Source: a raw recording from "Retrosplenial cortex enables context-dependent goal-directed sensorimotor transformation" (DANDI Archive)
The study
Thirsty head-fixed mice lick for water within 1 s of a brief deflection of one whisker, rewarded in only one of two background noises, which alternate every 20 trials. Licking after a tone is always rewarded. The authors ask how context changes cortical activity flow from sensation to movement.

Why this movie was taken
One of many task sessions, not chosen for its content. Awake mouse RD044, left dorsal cortex through cleared skull, widefield; single cells unresolved. GCaMP6f in layer 2/3 excitatory neurons (line inferred): brighter means more population calcium, but blood volume also alters brightness. One dF/F panel, each pixel's 25th percentile subtracted, -2.2% black to +3.6% white; no haemodynamic, motion or bleaching correction. Anterior right, lateral up, midline bottom; top right corner outside brain. 200 frames, 0-29.85 s, 15 raw frames averaged per frame (0.15 s). Events: 2.9 s whisker, brown noise (unrewarded), first lick ~3.2 s, no water; 15.0 s no stimulus, no lick response; 28.8 s whisker, pink noise (rewarded), first lick ~29.0 s, water. Other movements unlisted. Approximate atlas positions (x,y %): whisker S1 36,42; whisker S2 34,26; tongue/jaw S1 61,41; tongue/jaw M1 74,52; anterolateral motor 80,66; whisker M1/M2 70,81; retrosplenial 43,90.

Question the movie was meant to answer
Does cortical signal change around whisker deflections and licks, where and when, and does it differ between contexts?

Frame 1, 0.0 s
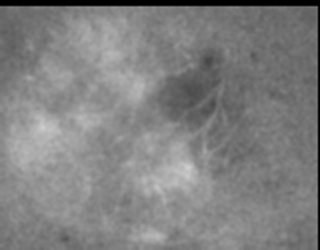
The layer 2/3 excitatory neurons of this dorsal cortex are in ongoing, patchy activity, about 3 s before the first whisker deflection. From other work, whisker touch reaches whisker S1 and S2 through the brainstem and thalamus. These areas excite whisker motor cortex, and licking engages anterolateral motor and tongue/jaw areas. The experiment asks whether the same deflection is routed to movement differently when the background noise signals reward or no reward. GCaMP6f reports summed calcium in cell bodies and neuropil, so each bright patch is a population signal.

Activity is now above each pixel's low reference in posterior cortex, probably visual areas, and in a patch medial to tongue/jaw S1, possibly limb sensorimotor cortex. A smaller patch near the midline lies by retrosplenial cortex, and whisker S1 is only modestly raised. Tongue/jaw S1 is darkest, below its own reference, while frontal motor cortex is fairly flat. This fits a mouse that is not licking but perhaps moving its limbs or body, though neither is shown. Branching vessels stand out across tongue/jaw S1 and M1, so blood volume or slight brain motion may shape the signal there, and part of the dark patch could be haemodynamic.

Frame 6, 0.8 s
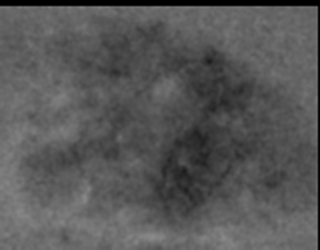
The burst of ongoing activity is dying away across dorsal cortex, about 2 s before the whisker deflection, so this is internal or movement-related fluctuation rather than a response to the stimulus. Posterior cortex and whisker S1 dim from raised to near or below reference. The presumed limb sensorimotor patch changes most: it loses much of its excess within about 0.2 s, then from about 0.5 s falls to become one of the darkest regions. The low region in tongue/jaw S1 spreads anteriorly toward M1 and joins it, while a small patch between tongue/jaw S1 and whisker S1 recovers. The midline patch near retrosplenial cortex stays slightly raised.

The first fall is probably layer 2/3 firing stopping while GCaMP6f releases calcium, which takes a few hundred milliseconds. The later undershoot where signal had been high could be quieter neurons, but blood volume rising after activity would absorb light and look the same. These frames cannot separate them.

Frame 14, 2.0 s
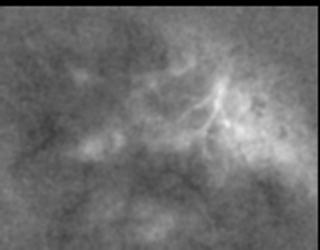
Well before the whisker deflection, orofacial motor cortex switches from low to high signal, so this is spontaneous or movement-related. The depression first deepens by 0.9 s across sensorimotor cortex, then lifts region by region. A patch posteromedial to whisker S1, probably posterior parietal cortex, rises by 1.2 s. Frontal cortex follows from about 1.5 s, and by 1.8–2.0 s tongue/jaw M1 and the area reaching anterolateral motor cortex are among the brightest regions. The presumed limb area recovers last, while whisker S1 and whisker motor cortex stay low, so the rise is selective. Layer 2/3 neurons there may be firing with a jaw or tongue movement, but none is recorded.

Blood also contributes: a branching vessel between tongue/jaw S1 and M1 brightens from about 1.2–1.4 s, before most tissue around it. Less absorbing blood, perhaps through constriction, would do this; slight brain motion is an alternative. The broad frontal rise beyond the vessel is more likely to include calcium. Any response at 2.9 s will start from this unsettled baseline.

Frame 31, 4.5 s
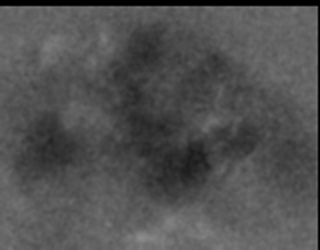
Around the unrewarded whisker deflection and lick, activity rises first in tongue/jaw S1 and then in presumed limb sensorimotor cortex, with no distinct focal rise in whisker S1 or S2. The earlier frontal activation fades by 2.4 s, but frontal orofacial cortex reactivates briefly at 2.7 s, just before the deflection, so the mouse may already be preparing or making a movement. A patch at tongue/jaw S1 appears at 2.9 s, in a frame that overlaps stimulus onset, and peaks at 3.0–3.15 s, around or just before the first lick. Dark streaks at the lateral frontal edge at 3.0–3.15 s show that the brain shifts then, as it may when the jaw and tongue start to move.

After the first lick the tongue/jaw focus fades and presumed limb cortex takes over, strongest at about 3.4 s and still raised at 3.6 s, while anterolateral and whisker motor cortex are low. Layer 2/3 neurons there are probably carrying movement or sensory feedback. In other work, one-whisker deflection excites small foci in whisker S1 and S2 (PMC8285666); such a response could be missed or masked here.

The medial signal collapses by 4.1 s and is deeply depressed by 4.5 s, along with posterior cortex and the anterior edge of whisker S1, from reduced firing, delayed blood inflow, or both. One trial cannot show a context effect.

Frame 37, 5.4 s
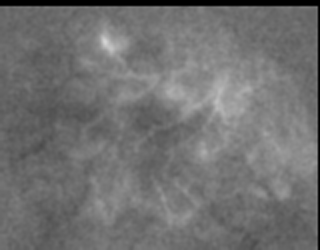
Sensorimotor cortex abruptly leaves its depressed state, with no listed stimulus and about 1.5 s after the first lick. At 4.7 s a sharply bounded zone just medial to tongue/jaw S1 activates and extends anteromedially toward whisker motor cortex, while presumed limb and posterior cortex remain depressed. A focal jump within about 0.15 s suits layer 2/3 firing and GCaMP6f better than slower blood-volume change, perhaps with an unrecorded movement or further licking. By 4.8 s nearly the whole cortex has stepped up together, with fine streaks at the lateral frontal edge, so brain motion may add to this broader rise. The focus fades by 5.0–5.1 s.

A second, patchier phase follows: posterior cortex dips again by 5.3 s, then orofacial sensorimotor cortex brightens. A small focus lateral to whisker S2, possibly near auditory cortex, builds from 5.0 s and is strongest at 5.4 s, too late to be the whisker response. Branching vessels brighten together at 5.3–5.4 s, some beside dark streaks, so brain motion or reduced blood absorption probably contributes to this later signal.

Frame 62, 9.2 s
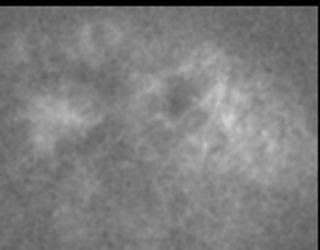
With no listed stimulus, the cortex moves through successive regional activations rather than rising and falling as a whole. At 6.0 s orofacial sensorimotor cortex is strongly active, from the anterior edge of whisker S1 through tongue/jaw S1 toward M1, while posterior cortex is depressed and presumed limb cortex is quiet. By 6.6 s the balance reverses: limb and posterior areas rise and tongue/jaw S1 falls, dipping below reference at 7.2 s before a smooth focus there reactivates, strongest around 7.8 s. Layer 2/3 neurons may be following unlisted jaw, tongue and limb movements. Two orofacial peaks do not establish a rhythm.

The interval's strongest signal comes next. From 8.1 s a wedge medial to tongue/jaw S1 brightens along the branching vessel, saturates at 8.25–8.4 s, and then spreads along the vessel through 8.9 s, with a separate lateral focus, possibly auditory. In a mouse carrying calcium-insensitive GFP in this task, vessel trees and the tissue around them can brighten just as much, so reduced blood absorption probably contributes strongly here, whatever the neurons do. By 9.2 s the vessel has faded, leaving a modest posterior, probably visual, patch and a broad frontal signal. Such large spontaneous swings make it harder to attribute the activity around 2.9–3.6 s to the whisker or lick.

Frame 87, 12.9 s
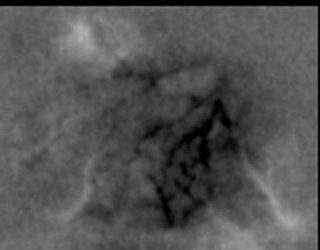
A large burst of activity in presumed limb sensorimotor cortex is followed by an undershoot in which blood plainly takes part, with no listed stimulus. First, a smaller focus anteromedial to whisker S1 peaks at 10.4 s and is gone by the general lull at 11.1 s. Between 11.4 and 11.6 s the whole cortex steps up, with streaky texture over lateral frontal cortex that shows the brain shifting. By 11.7 s the presumed limb area is the brightest region, so its layer 2/3 neurons probably fire during a body movement. It dips slightly and then surges again at 12.4 s, when most of dorsal cortex rises together, including a lateral focus that is possibly auditory and another near whisker S2, perhaps from self-generated whisker touch.

The limb signal collapses within about 0.3 s, and by 12.9 s a branching vessel network there is far darker than the tissue. About 1.2 s after the burst began, this fits functional hyperaemia: arterioles dilate and blood absorbs more light. It strengthens the haemodynamic reading of earlier undershoots, although firing probably also fell. Two vessels outside this area brighten, through opposite blood change or motion, while the possible auditory focus outlasts the burst.

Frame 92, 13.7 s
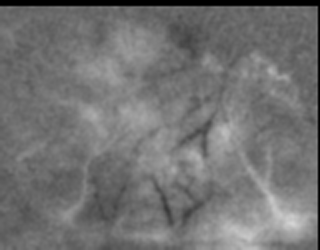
The undershoot in presumed limb cortex deepens, then lifts faster than its blood vessels clear, so layer 2/3 neurons are probably becoming active again while blood volume is still raised. By 13.1–13.2 s the depression has spread from the branching vessels into the tissue between them, as blood filling capillaries, falling calcium, or both would do. From 13.3 s the tissue brightens quickly, by almost 2% in 0.3 s, and is back at reference at 13.5 s while the vessels are still about 1% below it; by 13.7 s patches of tissue are above reference and the vessels still form a dark tree. Reduced and then renewed calcium in the tissue probably contributes substantially.

The recovery is broad. Posterior cortex dips at 13.2–13.3 s and then rises, and modest patches appear around whisker S1 and S2 with no listed deflection. Medial frontal cortex, near whisker motor cortex, is also raised. A beaded bright streak over lateral frontal cortex from 13.3 s suggests brain motion, so an unlisted movement may accompany this reactivation.

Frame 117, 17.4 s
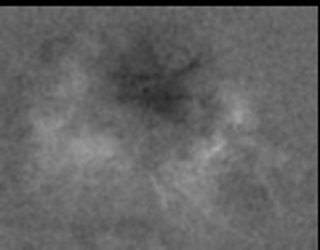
Around the no-stimulus trial, with no lick response recorded, the cortex produces one of its largest activations, building from about 0.6 s after trial onset and peaking at 16.2–16.4 s. Before this, orofacial frontal cortex and a focus behind whisker S1 activate at 14.3 s while presumed limb cortex is below reference again, so its recovery was brief. A compact focus by tongue/jaw M1 then appears at 14.9–15.0 s and is strongest at 15.2 s, straddling the 15.0 s onset, while posterior cortex dips. Because it starts before or at onset, no trial event explains it; a jaw or tongue movement short of a detected lick is possible.

Activity is modest at 15.6 s, then spreads. The same tongue/jaw M1 focus is strongest at 15.9 s, and at 16.2 s the peak moves to a spot just anteromedial to whisker S1, with raised signal across sensorimotor cortex and a separate lateral focus, possibly auditory. Layer 2/3 populations are probably firing with an unlisted body or face movement. By 16.8 s the signal has retreated medially, and by 17.4 s cortex between whisker S1 and tongue/jaw S1 is depressed. A dark vessel there suggests blood inflow added to falling calcium, yet the low lies lateral to the strongest focus, so it does not simply mirror the burst.

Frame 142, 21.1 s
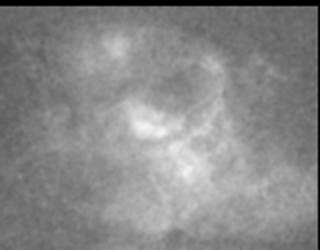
With no listed stimulus, the cortex runs through shifting regional activations that end in a large sensorimotor burst. The low between whisker S1 and tongue/jaw S1 largely lifts by 18.0 s, when tongue/jaw S1 and cortex medial to it are active. Foci lateral to this low and in posterior, probably visual, cortex lead at 18.6 s, then presumed limb cortex and a patch posteromedial to whisker S1 at 19.2 s. That patch is deeply depressed by 20.0 s yet raised again at 20.6 s. No vessel tree stands out in it, so falling calcium probably contributes, although blood in capillaries could add.

By 21.1 s the strongest signals lie anteromedial to whisker S1, as at 10.4 and 16.2 s, and in presumed limb cortex, with a separate lateral focus, possibly auditory. Medial frontal cortex is raised, but part of tongue/jaw S1 is not. Layer 2/3 neurons there may repeatedly join in an unlisted trunk or limb movement rather than licking.

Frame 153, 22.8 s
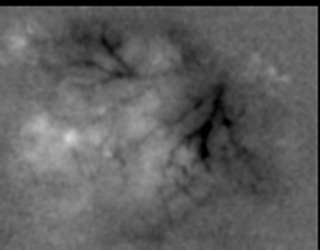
The burst restarts in a larger form, and blood inflow probably follows it. After a partial lull at 21.5 s, presumed limb cortex activates strongly at 21.8 s and peaks around 21.9 s, joined by posterior, probably visual, cortex and a focus near whisker S2. With no listed stimulus, an unlisted body movement is likely; a dark streak at the lateral frontal edge suggests the brain shifted. By 22.2 s the limb population stays intense, with a band reaching laterally along the anterior edge of whisker S1, while cortex lateral to tongue/jaw S1 dims.

The vessel tree between tongue/jaw S1 and M1, bright at 21.5 s, begins to darken at 22.5 s and is almost black by 22.8 s, as is another near whisker S2. About a second after the peak, this suits arteriolar dilation better than motion, which should leave bright flanks. Tissue between the limb vessels stays near or above reference, so neuronal signal has fallen but not vanished, and posterior cortex remains raised.

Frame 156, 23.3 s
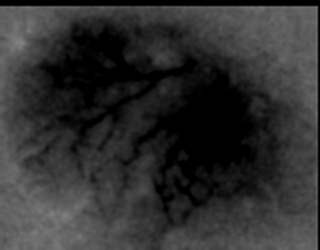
Blood now dominates the signal: a surge of haemoglobin is probably filling the arterial trees over lateral sensorimotor cortex, about 1.4 s after the 21.9 s burst peak. By 22.9 s finer branches stand out across whisker S1 and presumed limb cortex. By 23.1 s the trees widen and extend posteromedially, and by 23.3 s tongue/jaw S1 and adjoining M1 are uniformly black, as is cortex around whisker S2. The trunks lie laterally, as expected for middle cerebral artery branches, which dilate and absorb more light.

The deepest low lies over orofacial cortex rather than the presumed limb and posterior areas that were most active, so it follows vascular territory more than local firing; a movement- or arousal-linked dilation may contribute. Tissue islands between vessels darken less, while retrosplenial and far anterior cortex stay near reference. Posterior foci fade by 23.1 s, probably partly as calcium falls. Where the display is saturated, layer 2/3 firing cannot be judged.

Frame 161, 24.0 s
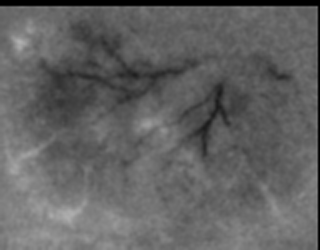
The blood surge is receding, and layer 2/3 populations are probably becoming active again beneath it. The orofacial low persists until 23.6 s, while fine medial branches fade into the diffuse tissue darkening, as expected if blood passes from arterioles into capillaries. The low then shrinks from 23.7 s. Between 23.9 and 24.0 s nearly all of dorsal cortex steps up, tissue around the tongue/jaw vessels by more than 1%, leaving only narrowed dark trunks there and around whisker S2. Tissue recovering ahead of its vessels, as at 13.7 s, suggests rising calcium adds to falling blood volume. A new dark streak at the lateral frontal edge marks a brain shift in the same frame, so motion may also add to the step.

A focus lateral to tongue/jaw S1 brightens at 23.7 s and fades as another appears anteromedial to whisker S1, where earlier bursts peaked. This is probably renewed firing, without a listed stimulus. A diffuse low remains behind whisker S1. Bright vessel-like streaks in posterior and medial frontal cortex may be reduced absorption or brain motion, so signal along them is not clearly neuronal.

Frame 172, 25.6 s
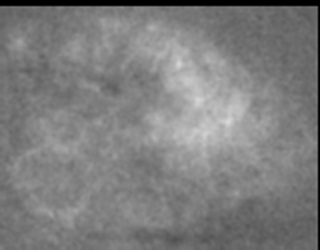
A face-related sensorimotor network probably activates, then its activity shifts from cortex just in front of whisker S1 into tongue/jaw S1. The vessel trees fade almost completely by 24.3 s as blood volume returns toward reference. From a modest rise at 24.6 s, an intense focus erupts by 24.9 s between whisker S1 and tongue/jaw S1, with a second lobe laterally and a patch in medial frontal cortex near whisker motor cortex. In other work, primary sensory areas often coactivate with secondary and motor partners; these three sites may be such a set. The smooth, rapid focus follows no vessel pattern, so layer 2/3 firing is the likely source.

The focus weakens by 25.1 s, probably as calcium falls. By 25.6 s a weaker, broader signal covers tongue/jaw S1 and reaches toward M1, while medial frontal cortex has dimmed. Nose or whisker movement followed by jaw movement could produce this order, but no stimulus or movement is listed. The sharp bright edge at 25.4 s may be brain motion.

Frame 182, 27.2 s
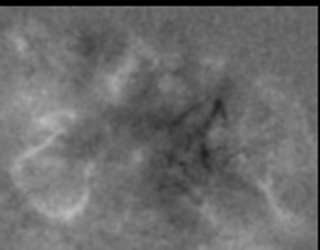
Activity passes from orofacial into presumed limb sensorimotor cortex, which fires a brief, intense burst and then probably receives a local surge of blood. Two small foci stand out around tongue/jaw M1 at 25.9 s. By 26.1 s the signal spans tongue/jaw S1, M1 and cortex medial to them, with a separate lateral patch. At 26.4 s the limb population saturates the display; tongue/jaw S1 has dimmed while tongue/jaw M1, strongest at 26.3 s, is still raised. An unlisted face movement that grew into a limb or trunk movement could explain this order.

The limb signal falls steadily: it is still about 2% above reference at 26.7 s, and the focus is gone by about 26.9 s, a decline that suits falling calcium. A low then starts near tongue/jaw S1, and by 27.2 s a dark vessel tree reaches medially into the former focus. This delay of about 0.8 s suits arteriolar dilation, here closely matched to the active cortex and milder than the surge at 23.3 s. Posterior and medial frontal vessels stay bright, so they may be veins carrying different blood changes, or show brain motion. Central sensorimotor cortex is now at or below reference.

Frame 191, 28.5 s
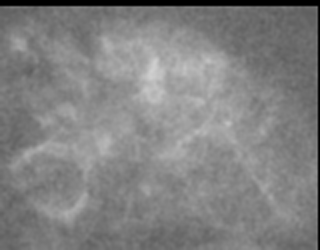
The blood surge passes, and lateral orofacial cortex becomes active just before the whisker stimulus. At 27.3 s dilated vessels reach into fine branches over presumed limb cortex. By 27.6 s they blur into a diffuse tissue low, as blood moving from arterioles into capillaries would do, with low calcium possibly adding. The low shrinks to a spot medial to tongue/jaw S1 by 27.9 s and is gone by 28.2 s.

Meanwhile a smooth band of retrosplenial cortex brightens at 27.9 s with posterior, probably visual, cortex, then fades by 28.2 s. This is probably a brief layer 2/3 activation of a medial-posterior network.

Signal then rises near tongue/jaw S1 and M1, and by 28.5 s across lateral cortex, strongest between whisker S1 and tongue/jaw S1. The branch that was dark is now bright, so falling blood volume or motion contributes, but the smooth focus is probably neuronal. The cortex is therefore raised about 0.3 s before the deflection, and this activity cannot be a whisker response.

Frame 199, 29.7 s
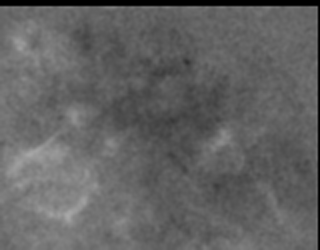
After the rewarded whisker deflection, sensorimotor cortex activates strongly, and the peak moves from a spot in front of whisker S1 to presumed limb cortex. The orofacial activity present before the stimulus does not clear: it dims slightly at 28.7 s and strengthens again at 28.8 s, in the frame that contains the deflection. At 28.9 s a new focus appears roughly 0.9 mm anterior to the approximate whisker S1 position, with another lateral to it. This pair may be layer 2/3 neurons answering the deflection, as whisker S1 and S2 do in other work (PMC8285666). But the main focus lies within about 0.4 mm of those that arose without a stimulus at 10.4, 16.2 and 21.1 s, and this frame probably overlaps the lick, so a movement-related origin is as likely. Medial and frontal cortex are already broadly raised, and a dark lateral frontal streak suggests brain motion.

By 29.1 s, after the first lick, presumed limb cortex is strongest and tongue/jaw M1 has its own patch, probably reflecting movement and feedback. The signal fades by 29.3 s and sensorimotor cortex is diffusely low by 29.6–29.7 s, probably from falling calcium with some blood inflow; a small tongue/jaw M1 patch remains.

The unrewarded trial also ended in medial activation and undershoot. Both mouse responses included licking, so one trial each cannot isolate context.

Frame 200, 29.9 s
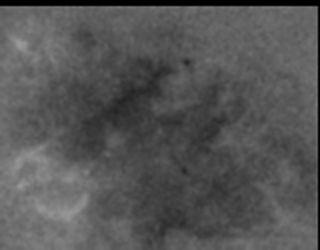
The undershoot after the rewarded whisker deflection and lick deepens and spreads, so the cortex ends the recording quieter, more blood-filled, or both. About 0.8 s after the 29.1 s peak, the deepest low forms a smooth oblique band through whisker S1 and into cortex posteromedial to it, replacing a small raised patch there. Medial sensorimotor cortex darkens too, down to the midline. No clear vessel tree stands out, unlike at 22.8 or 27.2 s, so falling layer 2/3 calcium probably contributes, although capillary blood could give the same diffuse low.

The tongue/jaw M1 patch has largely faded, although the mouse may still be drinking; later licks are not listed. Part of tongue/jaw S1 is less depressed than its surroundings, and posterior medial vessels stay bright.

Signal therefore changes around both whisker-and-lick events, but equally large unlisted swings and uncorrected blood and motion effects leave sensory, motor and context contributions unseparated.

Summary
Layer 2/3 excitatory neurons of dorsal cortex exchange sensory and motor signals through connected areas. Here they were rarely quiet: regional activations lasting a few tenths of a second to about a second occurred mostly without listed events. Orofacial cortex activated around 2.0, 3.0, 6.0, 7.8, 15.2, 15.9 and 25.6 s. Presumed limb cortex, sometimes with a focus anteromedial to whisker S1, activated at 3.4, 11.7–12.4, 16.2, 21.1–21.9 and 26.4 s. Unlisted face, limb or body movements probably drove many of these.

Blood probably followed activity. Dark vessel trees appeared at 12.9, 22.8–23.3 and 27.2 s, about 0.8–1.4 s after strong bursts, as dilating arterioles would produce. A mouse with calcium-insensitive GFP in the same task showed such dark trees, diffuse lows, and brightening of vessels and tissue by about 3%, so slow or vessel-shaped signals, such as that at 8.3–8.9 s, need not be neuronal. Smooth, rapid foci without motion marks, such as that at 24.9 s, rose faster than anything in its movement-free frames and are the best evidence for calcium. Tissue sometimes recovered before its vessels (13.5, 24.0 s), so falling and renewed calcium probably contributed too.

Medial sensorimotor cortex was strong after both first whisker-trial licks (3.4 and 29.1 s), then low (4.5 and 29.7–29.9 s). The no-stimulus trial without a lick still contained tongue/jaw M1 foci at 15.2 and 15.9 s and a large burst at 16.2 s.

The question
Partly. Signal changes around both deflections and licks: in tongue/jaw S1 from 2.9 s, peaking at 3.0–3.15 s, then in presumed limb cortex at 3.3–3.6 s; and in front of whisker S1 with a lateral focus at 28.9 s, then in presumed limb cortex and tongue/jaw M1 at 29.1 s. The 28.9 s pair could be a whisker response, but it probably overlaps the lick, its main focus lies close to spontaneous ones, and orofacial cortex was already active at 28.5 s. Frontal cortex was likewise active at 2.7 s, before the first deflection. Bursts at 16.2 and 21.9 s were comparably large without a listed deflection or lick, and streaks marked brain motion at 3.0–3.15 and 28.9 s.

The movie does not answer the context question. Each noise has one whisker trial, baselines differ, the mouse licked in both, and only the second lick brought water.

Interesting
1. The focus anteromedial to whisker S1 returned at 10.4, 16.2 and 21.1 s, and nearby cortex at 24.9 and 28.9 s. It could belong to a limb, trunk or face movement network. Recurrence is clear; the cause is uncertain. Body and face video, aligned to bursts across sessions, would test this.

2. The dark surge at 23.3 s was deepest over lateral orofacial cortex rather than the medial areas most active at 21.9 s, whereas at 27.2 s it closely matched the preceding focus. Blood flow may combine local coupling with movement- or arousal-linked dilation; in other work, voluntary movement dilates cortical arterioles within about 0.6 s (PMC7556878). I am confident that blood contributes, less so about what drives it. Interleaved isosbestic excitation or green reflectance, with pupil recording, would separate these.

3. A curved bright line in posterior medial cortex showed at 12.8–13.7 s, returned with a brain shift at 21.8 s and was strong from 24.9 s to the end, whether sensorimotor cortex was active or low. It rose and fell with a straight line in medial frontal cortex, and in another session of this mouse it appeared abruptly as licking began, with motion marks. It is probably a vessel revealed by brain displacement, although a vein with its own blood dynamics remains possible. Vessel-diameter imaging and motion registration would tell.

